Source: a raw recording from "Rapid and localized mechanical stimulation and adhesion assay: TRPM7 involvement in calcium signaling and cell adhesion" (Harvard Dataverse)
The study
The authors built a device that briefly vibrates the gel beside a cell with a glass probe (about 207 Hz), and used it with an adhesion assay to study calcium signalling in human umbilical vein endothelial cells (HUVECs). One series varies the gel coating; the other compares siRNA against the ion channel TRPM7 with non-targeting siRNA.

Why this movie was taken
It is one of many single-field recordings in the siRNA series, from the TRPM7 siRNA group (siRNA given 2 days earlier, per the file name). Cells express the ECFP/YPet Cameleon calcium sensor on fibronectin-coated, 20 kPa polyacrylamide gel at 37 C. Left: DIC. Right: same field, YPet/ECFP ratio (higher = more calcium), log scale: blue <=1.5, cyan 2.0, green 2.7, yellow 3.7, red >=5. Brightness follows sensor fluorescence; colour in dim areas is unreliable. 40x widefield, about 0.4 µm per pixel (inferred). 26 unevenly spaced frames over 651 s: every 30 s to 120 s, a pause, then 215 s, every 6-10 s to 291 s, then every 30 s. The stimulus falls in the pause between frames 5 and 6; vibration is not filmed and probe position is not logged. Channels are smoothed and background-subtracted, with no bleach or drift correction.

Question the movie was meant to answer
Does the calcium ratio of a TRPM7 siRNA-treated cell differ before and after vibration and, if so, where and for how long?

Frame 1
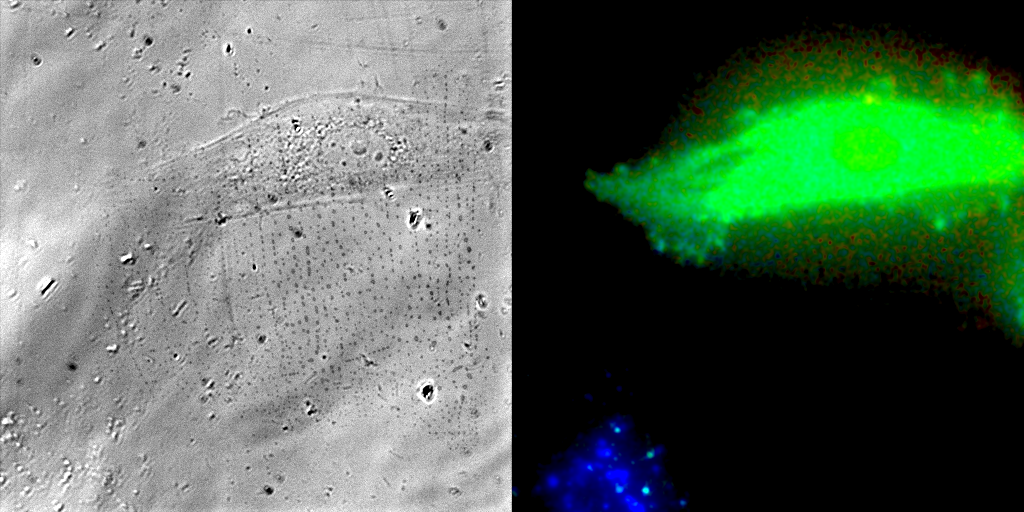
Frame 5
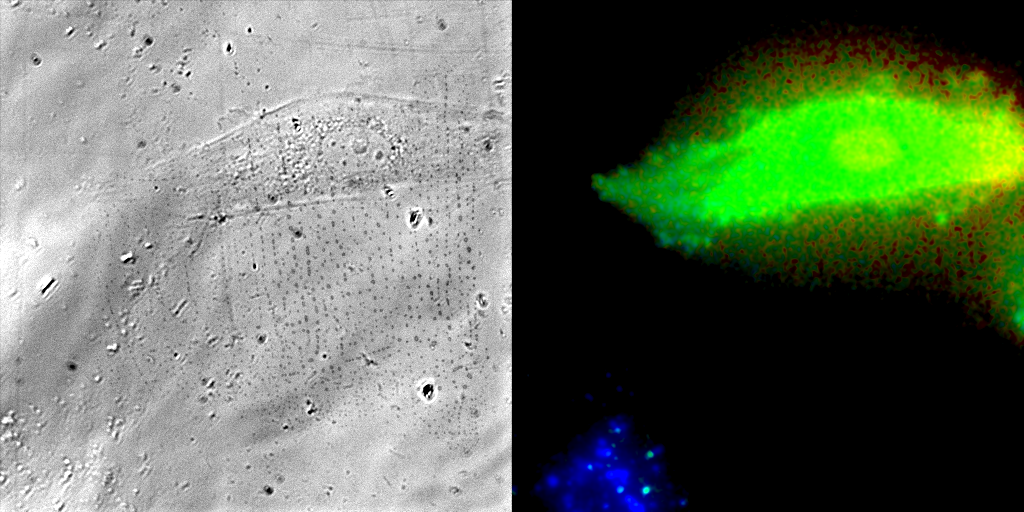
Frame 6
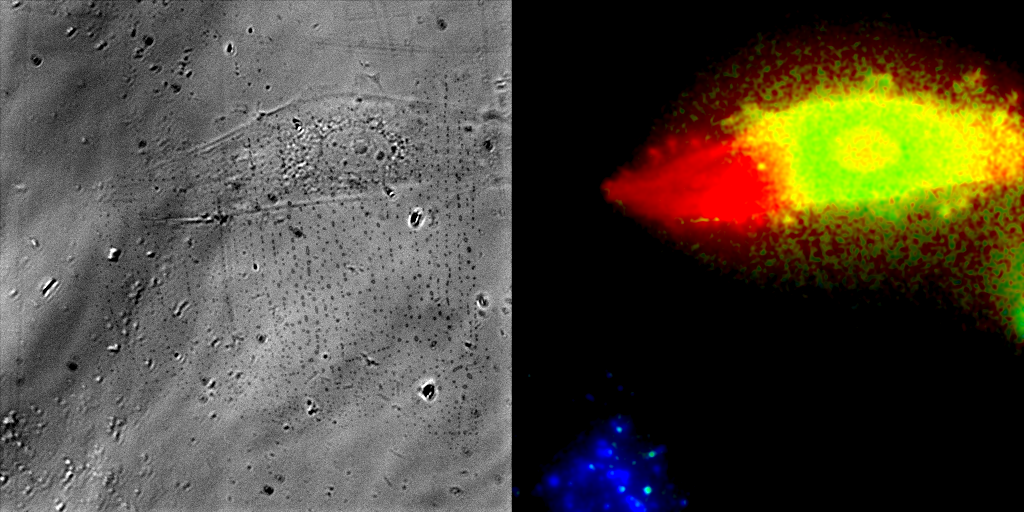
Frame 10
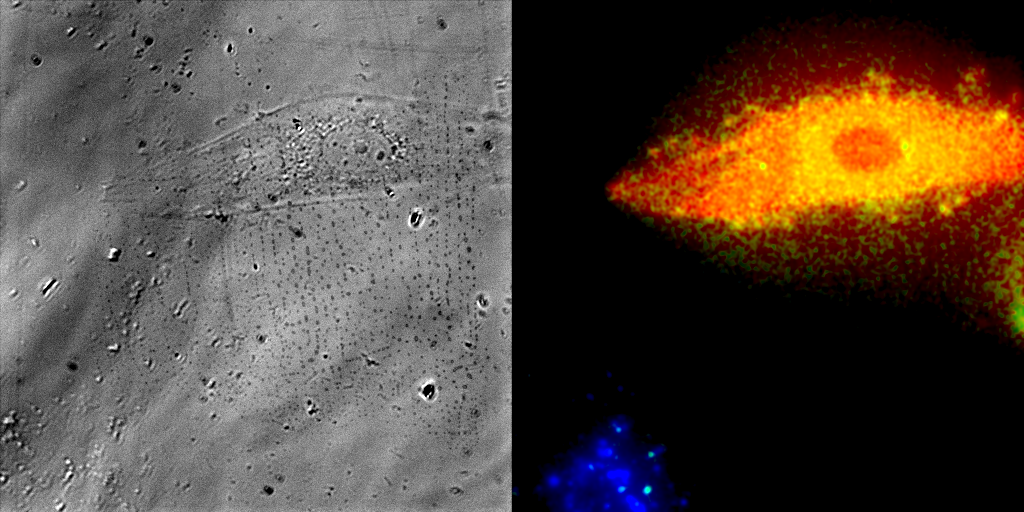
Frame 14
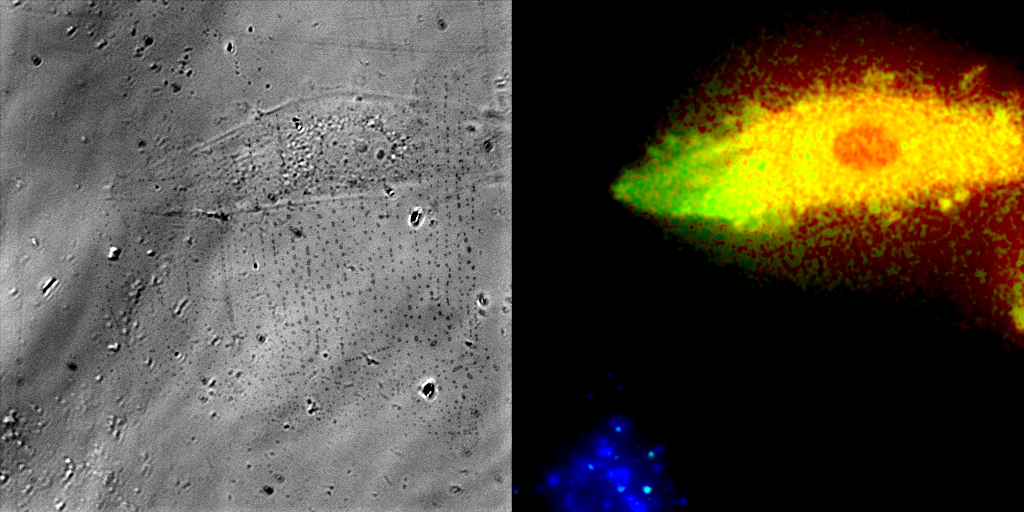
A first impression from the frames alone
The first post-vibration frame shows a steep calcium boundary close to the edge of the organelle-rich zone. In frame 6 the fan reads at least 5, while the body beyond a narrow transition reads 3.3 to 3.7. The transition lies about where the smooth lamella meets granular cytoplasm in DIC. One frame later (6 s by the schedule) the high zone has moved about 10 µm inward. From established knowledge, free spread of calcium should blur so steep a step within seconds to tens of seconds. So either the fan's rise began only shortly before frame 6, well after the last baseline frame, or organelles and pumps at the lamella base held it back for a time. A delayed onset would point to a slow step between vibration and entry. A held boundary would make the fan a real calcium compartment.

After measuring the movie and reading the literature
Calcium spreads inward just after a poke
In one blood-vessel cell, the first picture after the gel beside it was shaken shows very high calcium in the thin edge of the cell and less in its body, and the step moved inward and faded within tens of seconds, as a fresh local rise that is spreading would do.

What could not be tested comes first. The vibration time is not logged, the fan is clipped by the colour scale, and there are no organelle markers or drugs in this movie. The cause of the step is therefore inferred, from one event in one cell.

The step is real. The fan goes from about 2.7 in frame 5 to the ceiling of 5 in frame 6, then the ratio falls to about 3.3 over 20-25 µm toward the body. Image shift is under a pixel. Six seconds later the 4.0-4.5 contours have moved 9-11 µm inward, as the reader said, although the 4.8 contour moved only 1.3 µm. By frame 10 the step has mostly gone.

Its place is less exact than claimed. The granular zone begins, by eye, 75-77 µm from the tip. In frame 6 the steep part lies 8-16 µm outside it and runs obliquely. In frames 7-9 the 4.0 and 4.2 contours do rest near the edge. My automatic edge detection failed, so this match is visual. The ring around the nucleus reads lower than the nucleus even at baseline, and more so later, which may help to hold the contours there.

The reader offered a recent rise or a held compartment. A recent rise fits better. In 20 of 20 combinations of position and baseline correction, diffusion starting 1-2 s before frame 6 fitted better than a start 15 s or more before. These share the same two frames, so they show robustness to analysis and are not independent repeats. The diffusion constant is poorly fixed. A low-diffusion or extra-removal zone at the organelle edge barely improved a three-frame simulation (0.088 to 0.085), and all versions left a systematic misfit. Store release is not excluded.

A recent rise does not mean a slow step after vibration. The Methods say that imaging paused to place the probe and resumed immediately after the stimulus. Most of the 95 s gap was probably probe placement.

A one-sided front appears in 1 of 5 other movies, a non-targeting control, during a later rise and with faster filling. So a front can occur without TRPM7 knockdown; two cells cannot compare the groups. Four movies showed none.

The colour ceiling and one-after-the-other ECFP and YPet exposures can alter the apparent sharpness, while smoothing and band medians broaden it. None should produce a fan-to-body difference that lasts several frames.

The source paper says that calcium rises near the probe and less farther away. The nearest paper opened, PMC3203865, describes local and global responses in the same system. What remains here is one coarse example of a known behaviour.

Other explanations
(1) Slow step between vibration and rise: about 7%. It requires vibration well before frame 6, contrary to Methods; not strictly excluded because no trigger time exists.
(2) Organelle or pump barrier: about 8%. For: contours 4.0-4.2 stall at the granular edge in frames 7-9. Against: frame 6 step is 8-16 µm outside the edge and oblique; low-diffusion or extra-removal zones beyond 75 µm improve rms only from 0.088 to 0.085 or 0.086, and still prefer a recent onset. The ring reads 0.3 below the nucleus at baseline and 0.5-0.6 below in frames 10-12 (2.51 v 2.80; 3.94 v 4.44), so a standing offset may contribute to the stall.
(3) Store-release wave, alone or added: about 10% as the main cause. The whole body keeps rising in frames 6-10 (nucleus 3.7 to 4.4), and the group's earlier paper ties global rises to stores. Diffusion fits do not exclude it.
(4) Processing: the colour ceiling hides the top and can make the boundary look sharper in colour; ECFP and YPet are taken one after the other, which can distort a moving front; smoothing (1.5 px) and band medians broaden it. None should create a fan-to-body difference lasting several frames. As sole cause: about 2%.

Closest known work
PMC3203865 (opened) is nearest: same group, HUVECs, Cameleon, gel vibration. Same: responses near the probe (local, 20%) or over the whole cell (global, 80%); influx followed by store release proposed. Differs: horizontal vibration, no siRNA, three regions per cell, no front profile reported in passages read. Left as new: only one clipped, 6 s-spaced example of the moving step, not a new principle.
PMC4422584 (opened): source, same local-near-probe statement.
PMC4335178 (opened, passages): free calcium about 220 µm²/s in cytosol, slowed by buffers; neurons.
PMC4337650 (search opening only): laser-tweezer force, membrane and ER calcium in stem cells; different stimulus.
Two searches on organelle barriers gave no match; the search covers titles and abstracts only.

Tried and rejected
Principal-component axis skewed by lower-left debris, replaced by a tip-to-nucleus axis. Automatic DIC edge by row, too noisy. The first diffusion fit handled the colour ceiling wrongly after baseline division and used a range that made raw profiles uninformative (rms 0.091-0.099 for every onset time); repeated with the ceiling corrected and four bands. Barrier and sink models tried; gain 0.002-0.003 rms at 2 s. Image shift rejected as cause.

